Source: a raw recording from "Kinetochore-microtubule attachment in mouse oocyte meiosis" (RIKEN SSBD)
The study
The authors examine how kinetochore-microtubule attachment stability is regulated during meiosis I in mouse oocytes, including the roles of Aurora B/C kinase, kinetochore phosphorylation and bivalent stretching.

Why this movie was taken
It is one of a set of live confocal recordings of oocytes, made to follow kinetochores and chromosomes in an Aurora B/C inhibition experiment. The archive says AZD1152 (Aurora B/C inhibitor) was added 3 h after nuclear envelope breakdown. The frame of addition is not recorded, and the set may include untreated controls, so this oocyte's treatment is not certain although the file name contains "AZD". It is one of two recordings in the session, probably consecutive parts; the stage at the first frame is not recorded. Left: maximum projection of 17 planes 1.5 µm apart; green, mEGFP-CENP-C (kinetochores); magenta, H2B-mCherry (chromosomes). Right: transmitted light, middle plane only. Field 30 µm, 0.119 µm per pixel; 150 frames about 5.14 min apart, 0 to 766.5 min. Depth is lost in the projection. Whole-field jumps are probably microscope re-centring. Contrast is fixed, bleaching is uncorrected, and two frames are missing (black). It was not selected for its content and may be uneventful.

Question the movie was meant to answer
How do the positions and arrangement of kinetochores and chromosomes change over time in an oocyte from this Aurora B/C inhibitor set?

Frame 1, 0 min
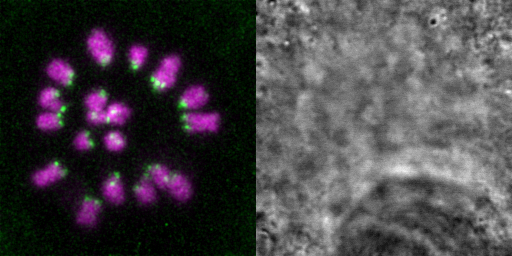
This is a mouse oocyte in meiosis I, where each pair of homologous chromosomes is held together by crossovers as a bivalent; the normal count is 20. Mouse centromeres lie close to the chromosome ends, so CENP-C marks kinetochores at the tips of the H2B-labelled chromatin. After nuclear envelope breakdown, oocytes build a spindle without centrosomes, and known work shows the bivalents first spread around it in a belt, then biorient and stretch as homologous kinetochores are pulled to opposite poles. Aurora B/C phosphorylates kinetochore proteins and loosens microtubule attachments, so inhibiting it should test how that control affects attachment and alignment.

Here the bivalents are separate, compact and not stretched. Most form a ring about 20 µm across, with their CENP-C spots at the inner end and their arms pointing outward. That fits prometaphase, with kinetochores engaging a central microtubule mass while arms are pushed out, probably a belt seen along the spindle axis. A few bivalents within the ring, some with spots over their chromatin, probably lie above or below the mass. A monopolar arrangement could look similar, since microtubules are unlabelled. Neither the drug's presence nor the exact time since envelope breakdown can be read from this frame.

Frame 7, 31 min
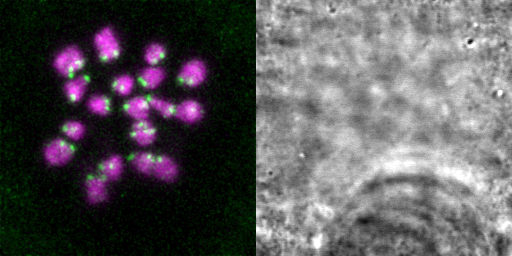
The bivalents are leaving the orderly ring and spreading through its interior, as expected if the spindle is reshaping and kinetochores are gaining or changing microtubule attachments. For the first 15 min the ring largely held while its members shifted and regrouped; by 26 to 31 min several bivalents sat well inside it, and the whole group had become slightly more compact.

Kinetochores no longer all face inward. On several bivalents CENP-C spots now lie at separate edges or over the chromatin, and one central bivalent has become a thin rod, apparently with CENP-C at both ends. That suggests its homologous kinetochores are being pulled apart, an early sign of biorientation, although a neighbour overlapping in projection could mimic it. Most bivalents remain compact, so stretching is not general.

Probably the microtubule mass is elongating or tilting, so part of the rearrangement may be a changed view of the belt. No metaphase plate has formed, and these movements do not reveal whether the inhibitor is present.

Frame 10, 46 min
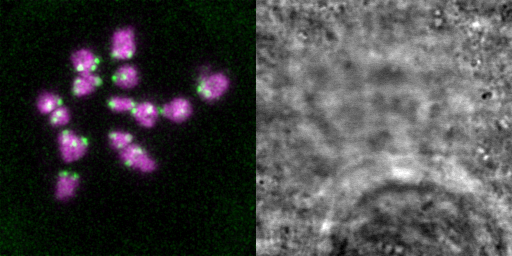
The bivalents are still in prometaphase: they keep changing position relative to one another, with no plate forming. The former ring has broken into clusters, with several bivalents gathered along one side and a short row across the middle. Probably unstable or lateral microtubule contacts are shifting them while the spindle reshapes.

Some are also leaving the imaged depth. Distinct bodies fall from about 18 to 14; one beside the centre dims at 41 min and is gone at 46 min, and a bivalent on the outlying side appears to be fading too. Overlap explains some of the loss, while spindle tilt or focal drift could explain the dimming, so chromosome number has not changed.

A thin rod about 3 µm long, with CENP-C at both ends, now lies largely clear of its neighbours. This strengthens the reading of poleward tension, although crowding at 41 min prevents confident tracking of its identity. Other bivalents remain compact, with kinetochores paired on the inward side, so biorientation is not general.

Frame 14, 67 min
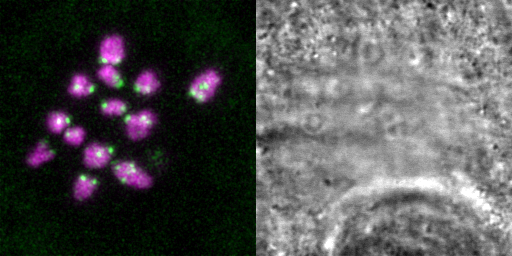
The oocyte remains in prometaphase: its bivalents keep shuffling without forming a plate. The clusters loosen into a more evenly spaced group, while two bivalents on one flank come together by 62 min and look like a single body at 67 min, through overlap or loss of one from the imaged depth. Bivalents are probably also moving through that depth. One at the edge of the group dims, nearly vanishes at 62 min, and is probably the body visible again at 67 min. A faint CENP-C patch without clear chromatin may belong to another at the depth limit.

The rod can be followed throughout with CENP-C at both ends, so its opposed kinetochores are a lasting arrangement, consistent with biorientation. Their separation stays about 2 to 2.5 µm, so tension is not visibly increasing and my earlier case for it was too strong. Many other kinetochores still face inward, and the outlying bivalent turns without joining the group. Attachments are probably still being made and lost, whether or not the inhibitor is present.

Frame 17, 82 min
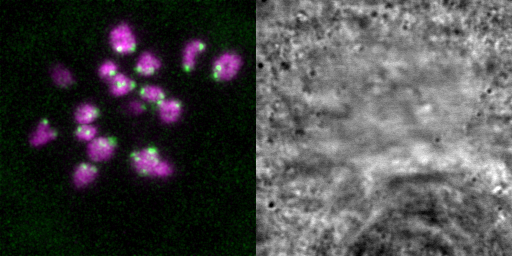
One bivalent beside the outlying one opens out, probably as its homologous kinetochores are drawn in opposite directions while their arms stay joined. At 72 min it is compact with both CENP-C signals on one side; by 77 min it has become an arc, and by 82 min a bent rod with CENP-C at its ends. The kinetochores separate from about 1.7 to 2.9 µm, mostly within one frame interval, then hold that spacing. Rotation could add to the change, but the unfolding chromatin favours a real pull. The outlying body carried about four CENP-C signals at 67 min, so my single "outlying bivalent" was probably two overlapping.

Elsewhere prometaphase continues. Several bivalents form a short oblique row, apparently including the earlier rod, whose kinetochores remain about 2.3 µm apart. Most others stay compact, and faint bodies suggest movement near the depth limits. Biorientation therefore seems piecemeal, without a plate.

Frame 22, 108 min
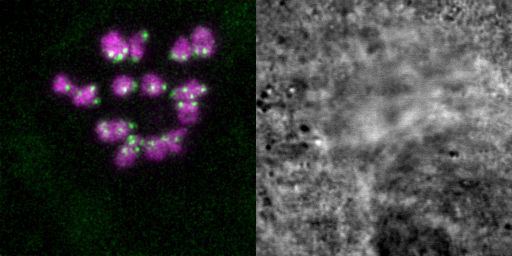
The bivalents close ranks without forming a plate. Between 87 and 98 min the oblique row disperses, and by 103 min many bivalents again surround an open interior, their CENP-C spots mostly facing inward. The group narrows from about 25 to 19 µm, and the outlying bivalent now sits beside a neighbour. Probably a central microtubule mass is drawing kinetochores in while pushing arms out, so the earlier ring break-up was at least partly reversible; spindle tilt could contribute. Bodies that fade and return on one flank show that movement through depth continues.

Biorientation still looks local. A neighbour of the earlier rod shows CENP-C at opposite ends, about 2.8 µm apart at 93 min, and the two then overlap with roughly parallel axes. The bent rod is not recognisable at 93 min, but a similar bivalent later shows the same spacing, about 2.8 µm, on a steeply different axis. These stretched bivalents therefore do not yet share one clear spindle axis, and the inhibitor's presence remains undetermined.

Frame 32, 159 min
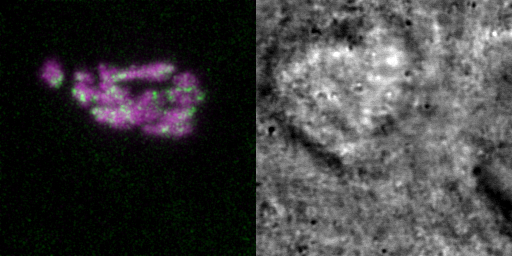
The oocyte gathers its chromosomes into one crowded group and then probably begins to divide, without first showing a clear metaphase plate. Until 123 min the bivalents remain mostly compact and separate. By 134 min many line up in rows along one flank, and by 144 to 149 min these merge into a tight cluster, leaving about six on the other side. By 159 min all but one visible body has joined or overlaps the group, which is drawn out to about 15 by 9 µm. Some chromatin forms strands, one about 8 µm long, lying along the group's long axis, probably because opposed kinetochores are pulling bivalents out, though end-to-end neighbours could look the same.

A rounded compartment with a dark rim, some 15 to 20 µm across, becomes distinct in transmitted light by 154 min and encloses most of the chromatin, then mainly one end of it by 159 min. It is separate from the rounded inclusion in view since the start. The oocyte surface is probably bulging around one end of the spindle, as in polar-body extrusion; in another oocyte of this set the cell edge bulges over one end of similarly elongated chromatin. A changed optical plane could contribute. CENP-C pairs cannot be assigned, and the inhibitor's presence remains undetermined.

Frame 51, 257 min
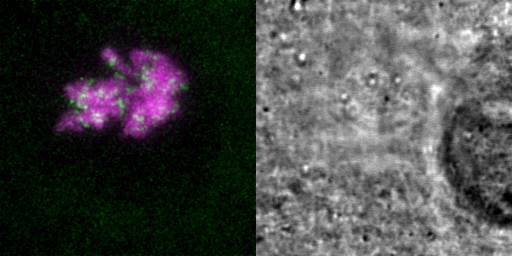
The attempted division fails: the chromatin stretches, collapses into one mass, and an hour later starts to loosen. By 165 to 170 min the last outlying body has joined and the chromatin is a bar about 20 by 7 µm, narrowed at its middle by 170 to 175 min, with one part inside the dark-rimmed compartment. That compartment is gone at 175 min, and by 190 min the bar has shortened to a rounded mass 11 µm across. Probably anaphase I began and the polar body was retracted, although lost view of the bulge through a change of plane is possible. Another oocyte of this set goes through a similar stretch, bulge and collapse. Retraction of a started polar body is known with the Aurora B/C inhibitors ZM447439 and AZD1152 (PMC3937256), so the sequence fits inhibition without proving it.

The mass stays compact through 226 min, with CENP-C spots scattered over its face. It may be chromosomes clumped between two divisions; a plate seen along the spindle axis would look similar.

A notch opens from about 231 min, a small body briefly parts from one corner at 247 to 252 min, and by 257 min two unequal lobes lie about 6 µm apart, still joined. Their irregular outlines and trailing chromatin suggest that the clump is loosening rather than separating homologues cleanly.

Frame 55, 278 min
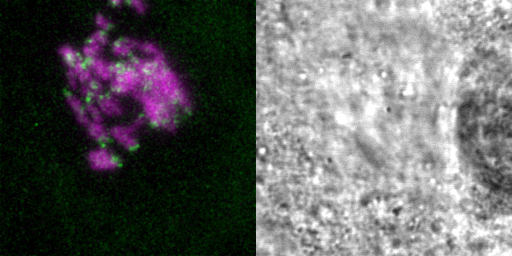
The clumped chromatin breaks up into many smaller bodies instead of completing a two-way split, so chromosomes are probably becoming individual again and being taken up by spindle microtubules. The two lobes stay in contact at 262 min, the smaller one opening into a loop. By 268 min they are joined by intervening chromatin, and by 273 to 278 min the group loosens into strands and small bodies. It grows from about 11 to at least 20 µm across the axis of the earlier split, with one body partly outside the field. One dense mass persists on the side facing the rounded inclusion.

Several protruding bodies carry CENP-C at their outer tips, with chromatin trailing, which suggests kinetochores are being pulled outward in more than one direction. Probably attachments are disordered on a spindle that is reforming or splayed. After the stretch and collapse seen earlier, this looks more like a second attempt at spindle assembly than a late anaphase I, but a collapsing plate or a tilting spindle could look similar, and overlap prevents counting. Disorder would fit Aurora B/C inhibition but does not prove it.

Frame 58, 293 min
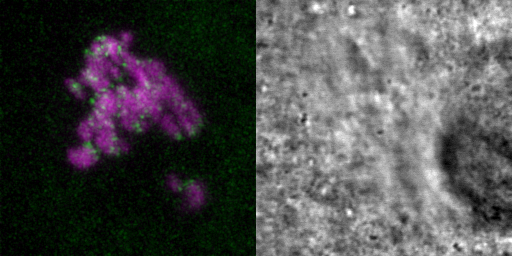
The chromatin neither divides nor disperses completely: most of it draws back together while two small bodies become stranded, which suggests unequal forces on different chromosomes. The main group is still loose at 283 min, splits into two broad arms by 288 min, and by 293 min is a denser wedge about 16 µm across. A body near the far edge of the field probably rejoins it by 288 min.

A rod about 3.5 µm long is isolated on the opposite side at 283 min, with CENP-C mainly at one end. Two such bodies are present at 288 min and they lie close together at 293 min, some 7 to 8 µm from the main group. The few isolated bodies that can be measured look smaller than the early bivalents and hold a smaller share of the total H2B signal, which hints that homologues have come apart; misaligned bivalents dimmed by depth are not excluded. In the arm nearest them, parallel chromatin strands end in CENP-C spots, so kinetochores are probably leading them poleward. The spindle is probably still reforming; no two-way segregation is visible.

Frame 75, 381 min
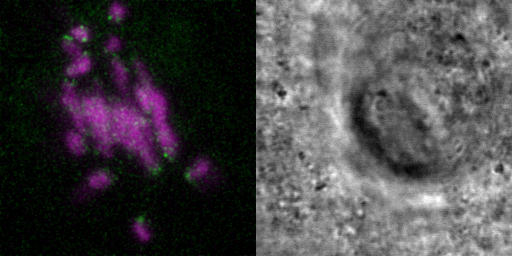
The chromatin now settles into a lasting bipolar-looking pattern: a central group with chromosomes stranded beyond both ends. By 309 to 324 min the wedge has become a band about 14 µm wide, with several small bodies beyond one end and three or four beyond the other. Strands in the band run roughly along the line joining these outliers, which favours a two-ended spindle.

The chromosomes have probably changed in kind. Isolated bodies now cover about 4 µm² and carry about 1/35 of the total H2B signal, against 7 µm² and 1/20 for the early bivalents. That is what single homologues would give, each with its sister kinetochores at one end, and many do show CENP-C at one tip. Bodies dimmed by depth could lower the share, while overlap in the crowded band should raise it. Univalents and failed division are known in oocytes given Aurora B/C inhibitors (PMC3937256), so this oocyte may be on a second, meiosis II-like spindle without having divided.

At the better-resolved end, CENP-C on strand tips and outlying bodies tends to face a shared region between them, probably a pole. Some outliers leave the field around 365 min, so their changing number is not reliable. No two-way segregation follows in nearly 90 min, and treatment remains uncertain.

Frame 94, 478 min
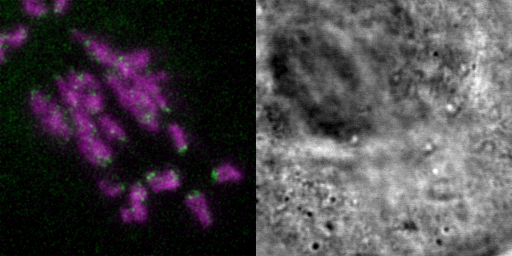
The spindle keeps its two-ended pattern, but one end recruits more chromosomes without dividing them all. By 412 min most outliers at the better-resolved end have either rejoined the central strands or left the imaged depth. From about 427 to 432 min chromosomes string out there again, and by 448 min a chromatin thread about 9 µm long reaches toward them, so some chromosomes are probably being pulled strongly. By 463 min the thread has shortened or parted.

The cell edge enters the field beyond this end from about 412 to 422 min, so the array probably lies closer to the cortex than before; spindle migration or re-centring of the view could explain it. No polar body forms.

About six bodies now ring a common region, most with CENP-C on the inner side and arms outward, probably marking a pole that holds kinetochores. Isolated bodies still carry only about 1/35 of the total H2B signal, so these are more likely separated homologues than bivalents with both kinetochores attached to one pole. Treatment remains uncertain.

The central chromatin splits into two masses, but the gap runs along the spindle axis, so this is not anaphase. The dark oval overlapping the chromatin is the inclusion visible since the start, not the spindle.

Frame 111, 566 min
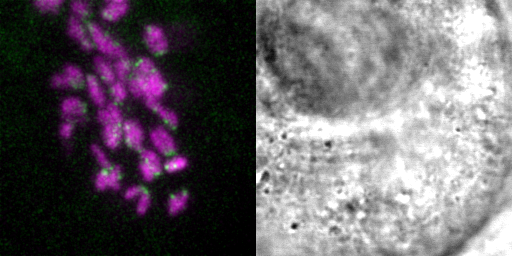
The chromosomes scatter along the spindle axis without dividing into two sets, so the central group is losing cohesion rather than entering normal anaphase. At 494 to 509 min, close-packed parallel strands still make up its core, and one at the edge is about 9 µm long. By 525 min that strand has given way to separate rods 3 to 5 µm long. They partly regroup at 535 to 550 min, then by 566 min become mostly short bodies spread over at least 25 µm, with no dense core.

At 514 to 540 min the outermost bodies lie only about 2 to 4 µm from the cell edge in the middle plane, so this end of the array sits close under the cortex. Even there, no polar body bulges out.

Tension has probably relaxed as long strands parted or recoiled. Near the better-resolved end, rods tend to carry CENP-C at the tip facing that end, while the outermost bodies face back, so kinetochores probably remain attached around this pole. By 566 min more than 20 bodies can be told apart, roughly 25 to 30. That exceeds the 20 bivalents expected and favours separated homologues, although overlap and long bodies counted twice make the figure rough. Treatment remains uncertain.

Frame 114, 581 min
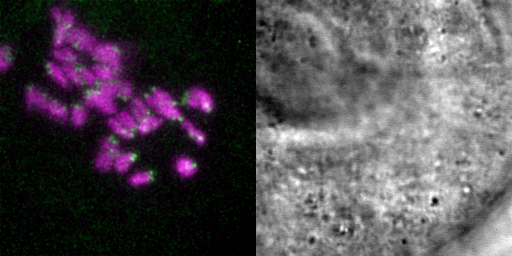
The chromosome array swings within the oocyte while keeping its two-ended organisation, probably because the whole spindle is turning. Its long axis changes by about 30 to 40° in 15 min while the cell edge stays nearly in place, so field re-centring alone cannot explain it. Some of the change could also be tilt through depth.

Chromosomes along the middle partly regroup: by 576 min several bodies merge into a central clump, and by 581 min the far half is a crowded mass. At the better-resolved end, about six bodies again surround a chromatin-poor region. Most, though not all, turn CENP-C toward it, so many kinetochores probably stay held at this pole as the spindle moves. From 576 min a thin rod carrying CENP-C lies here, and by 581 min it meets a neighbour end to end, so some local tension may persist.

No two-way segregation appears. The chromosomes are still probably separated homologues, and treatment remains uncertain.

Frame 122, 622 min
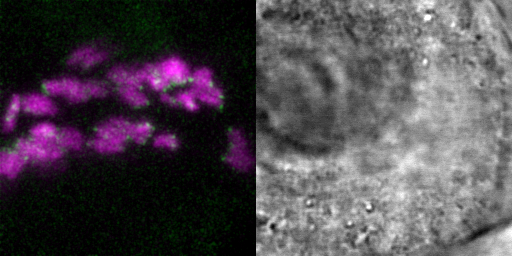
The chromosome array keeps turning and rearranges lengthwise, probably carried by a rotating or tilting spindle whose attachments persist. Its long axis swings a further 50° or so, most of it between 612 and 622 min, while the neighbouring dark inclusion stays roughly in place. A smoother, granule-poor zone beside the inclusion, overlapping the better-resolved end and reaching close to the cell edge, is probably part of the spindle.

From 597 to 607 min the chromosomes spread into roughly parallel rods, some about 4 µm long, many with CENP-C at the tip nearer that end. Kinetochores are probably being drawn toward this pole with arms trailing, as single homologues with paired sister kinetochores would be. By 617 min the bodies are rounder and clumped, so tension may have relaxed, although tilt could foreshorten them.

By 622 min two rows flank a narrow chromatin-free lane, with some CENP-C along its edges, perhaps because chromosomes lie around microtubule bundles. The gap follows the array's long axis, so this is not anaphase. One outlying body remains beyond the end, its CENP-C facing back. Treatment remains unresolved.

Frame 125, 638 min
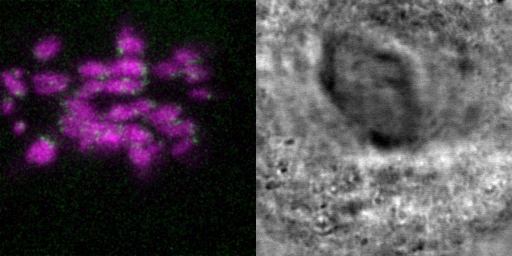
The chromosome array shortens at its better-resolved end without dividing, so many kinetochores probably remain attached to a spindle that is remodelling. Its long axis now changes little: the earlier turning has slowed. The outlying body stays apart through 633 min, then by 638 min has probably joined the group, unless it left the imaged depth.

The two rows loosen and regroup into close parallel rods. By 638 min chromatin strands about 5 to 8 µm long run along the array, though the longest may be end-to-end neighbours. Many carry CENP-C toward the better-resolved end, while some CENP-C on the core's opposite edge faces the other way. That fits poleward pulling from both ends. About six separate bodies lie beyond the far end; re-centring probably exposed some, so they are not newly expelled.

The inclusion now overlaps the array's centre in projection, which says nothing about the spindle's position. Treatment remains unresolved.

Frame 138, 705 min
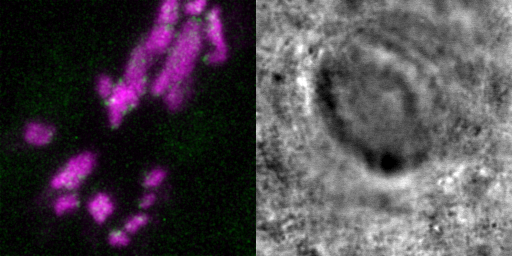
The chromosome array turns rapidly again, then pulls apart unevenly along its length, so the slowing at 638 min was only a pause. Its long axis swings roughly 90° by 669 min and changes less afterwards, while the dark inclusion keeps its orientation. At 653 to 669 min the nearest chromosomes lie about 7 to 9 µm from the cell edge in the middle plane, and from 689 min the edge has left the field, so this side of the array has probably drawn back from the cortex without a polar body forming.

A crowded core at 669 to 684 min thins by 694 min to a narrow chromatin link between an elongated rod and the main group. The link is broken at 700 min, and by 705 min a gap of about 5 µm crosses the array's axis. Parallel strands, one about 9 µm long, remain on one side; about eight mostly compact bodies lie on the other, several with CENP-C facing a shared open region. Probably their kinetochores are held near a pole.

Late, disordered anaphase of a second division is possible, but similar outliers existed before, some bodies probably entered the imaged depth, and the other end leaves the field. Treatment remains uncertain.

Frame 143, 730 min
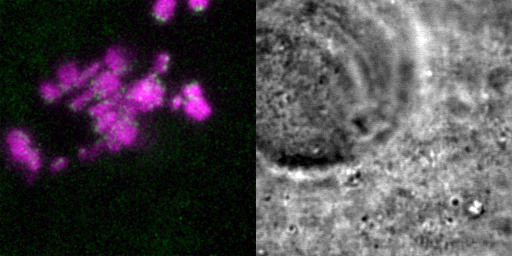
The chromosome array loses its lengthwise split and gathers again around a central group, so the gap at 705 min was not lasting segregation and late anaphase now looks less likely. The gap persists at 710 min, but by 715 min a strand reaches into it, and by 720 min small bodies and a dense clump with several CENP-C spots lie across it. The long parallel strands meanwhile break into shorter rods and rounded bodies, probably because tension relaxes, although tilt could foreshorten them.

By 725 to 730 min the core is about 15 by 12 µm, with shorter parallel rods still inside it and bodies stranded on several sides. Some carry CENP-C toward the group, including one whose kinetochore end faces it, so attachment to spindle microtubules probably persists. The array turns by roughly 30°, with scatter that could reflect a splayed spindle or bodies moving through depth. The chromosomes are still probably separated homologues, and treatment remains unresolved.

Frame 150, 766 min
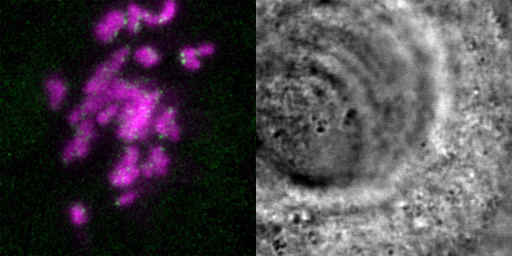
The chromosomes end the recording as they have been for hours: a crowded central group with others stranded beyond both ends, so the spindle probably still holds them without dividing them. At 736 min the core is a set of parallel rods; by 751 min it is more compact, then by 756 min it lengthens into strands about 8 to 10 µm long, though overlapping neighbours could produce these. By 761 to 766 min separate rods and clumps lie around a persistent dense core. The strand axis turns gradually, by roughly 10 to 25°.

At one end, by 766 min, several bodies surround a chromatin-poor region and many turn CENP-C toward it. A body at the other end also faces the core. Kinetochores are probably held around two poles, with arms outward. Isolated bodies still carry about 1/30 of the total H2B signal, against 1/20 for the early bivalents, so most are probably separated homologues sharing one undivided cell.

No polar body is visible in the field. Failed division and then lasting disorder fit Aurora B/C inhibition but do not prove the treatment.

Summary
In meiosis I, kinetochores attach homologous chromosomes, paired as bivalents, to spindle microtubules. Opposed pulling stretches bivalents, and Aurora B/C is known to destabilise incorrect attachments. At 0 min, compact bivalents form a prometaphase-like ring with CENP-C mostly inward. They shuffle, and a few become rods with CENP-C at both ends (31–108 min), suggesting piecemeal biorientation. They crowd together by 149–159 min, then stretch into a bar about 20 by 7 µm by 170 min while a dark-rimmed compartment encloses one end. The compartment is gone at 175 min and the chromatin collapses to an 11 µm mass by 190 min. This is probably an anaphase I whose polar body was retracted. The mass loosens from about 231 min and breaks up by 278 min. From about 309 min, a central group lies between stranded chromosomes, probably on a second, two-ended spindle. Isolated bodies now carry about 1/35 of the total H2B signal, against 1/20 early on, so homologues have probably separated within one undivided cell. Until 766 min, strands lengthen, shorten and regroup while the array turns, with no lasting two-way segregation.

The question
The movie answers it partly. Arrangement changes clearly: inward-facing ring (0 and 108 min), stretched bar (159–175 min), compact mass (190–226 min), break-up (231–278 min), wedge with two stranded bodies (293 min), then lasting scatter around a core (309–766 min). CENP-C shows kinetochore orientation well early on, but crowding and projection later prevent pairing and true distances. Chromosomes also leave the field or imaged depth. Univalent chromosomes and retracted polar bodies are known with the Aurora B/C inhibitors ZM447439 and AZD1152 (PMC3937256), and a second oocyte of this set follows the same course. That makes inhibition likely, but with treatment and timing unrecorded, no identified control and no microtubule label, the movie cannot prove it or measure attachment stability.

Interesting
1. The oocyte seems to leave meiosis I and build another spindle without dividing. Chromatin stretch and collapse are certain; the retracted polar body is moderately confident, because only one optical plane shows it and the plane may shift. The lower H2B share per body favours separated homologues, though depth dimming may bias it. Membrane and tubulin labels in 3D, with REC8 or separase-activity reporters, would test this.

2. Chromatin strands up to about 9 µm long repeatedly appear and shorten (448–463, 509–525, 705–720 min). Chromosomes may stretch and recoil as attachments fail. Confidence is moderate for the cycles, low for the cause, because neighbours may join end to end. Finer 3D tracking would help.

3. The array swings strongly at 566–622 and 638–669 min. One end comes within about 2 to 4 µm of the cell edge at 514–540 min and later lies farther away, with no polar body. Its spindle may be moved by actin or cortical forces. Confidence in turning is fairly high, in mechanism low. Microtubule and actin labels, with acute actin disruption, would test it.

4. A large rounded inclusion lies near or over the chromosomes from 0 min. Other oocytes in the set have rounded bodies, in at least one beside an intact nucleus, so it is neither the spindle nor a polar body. What it is remains unknown.

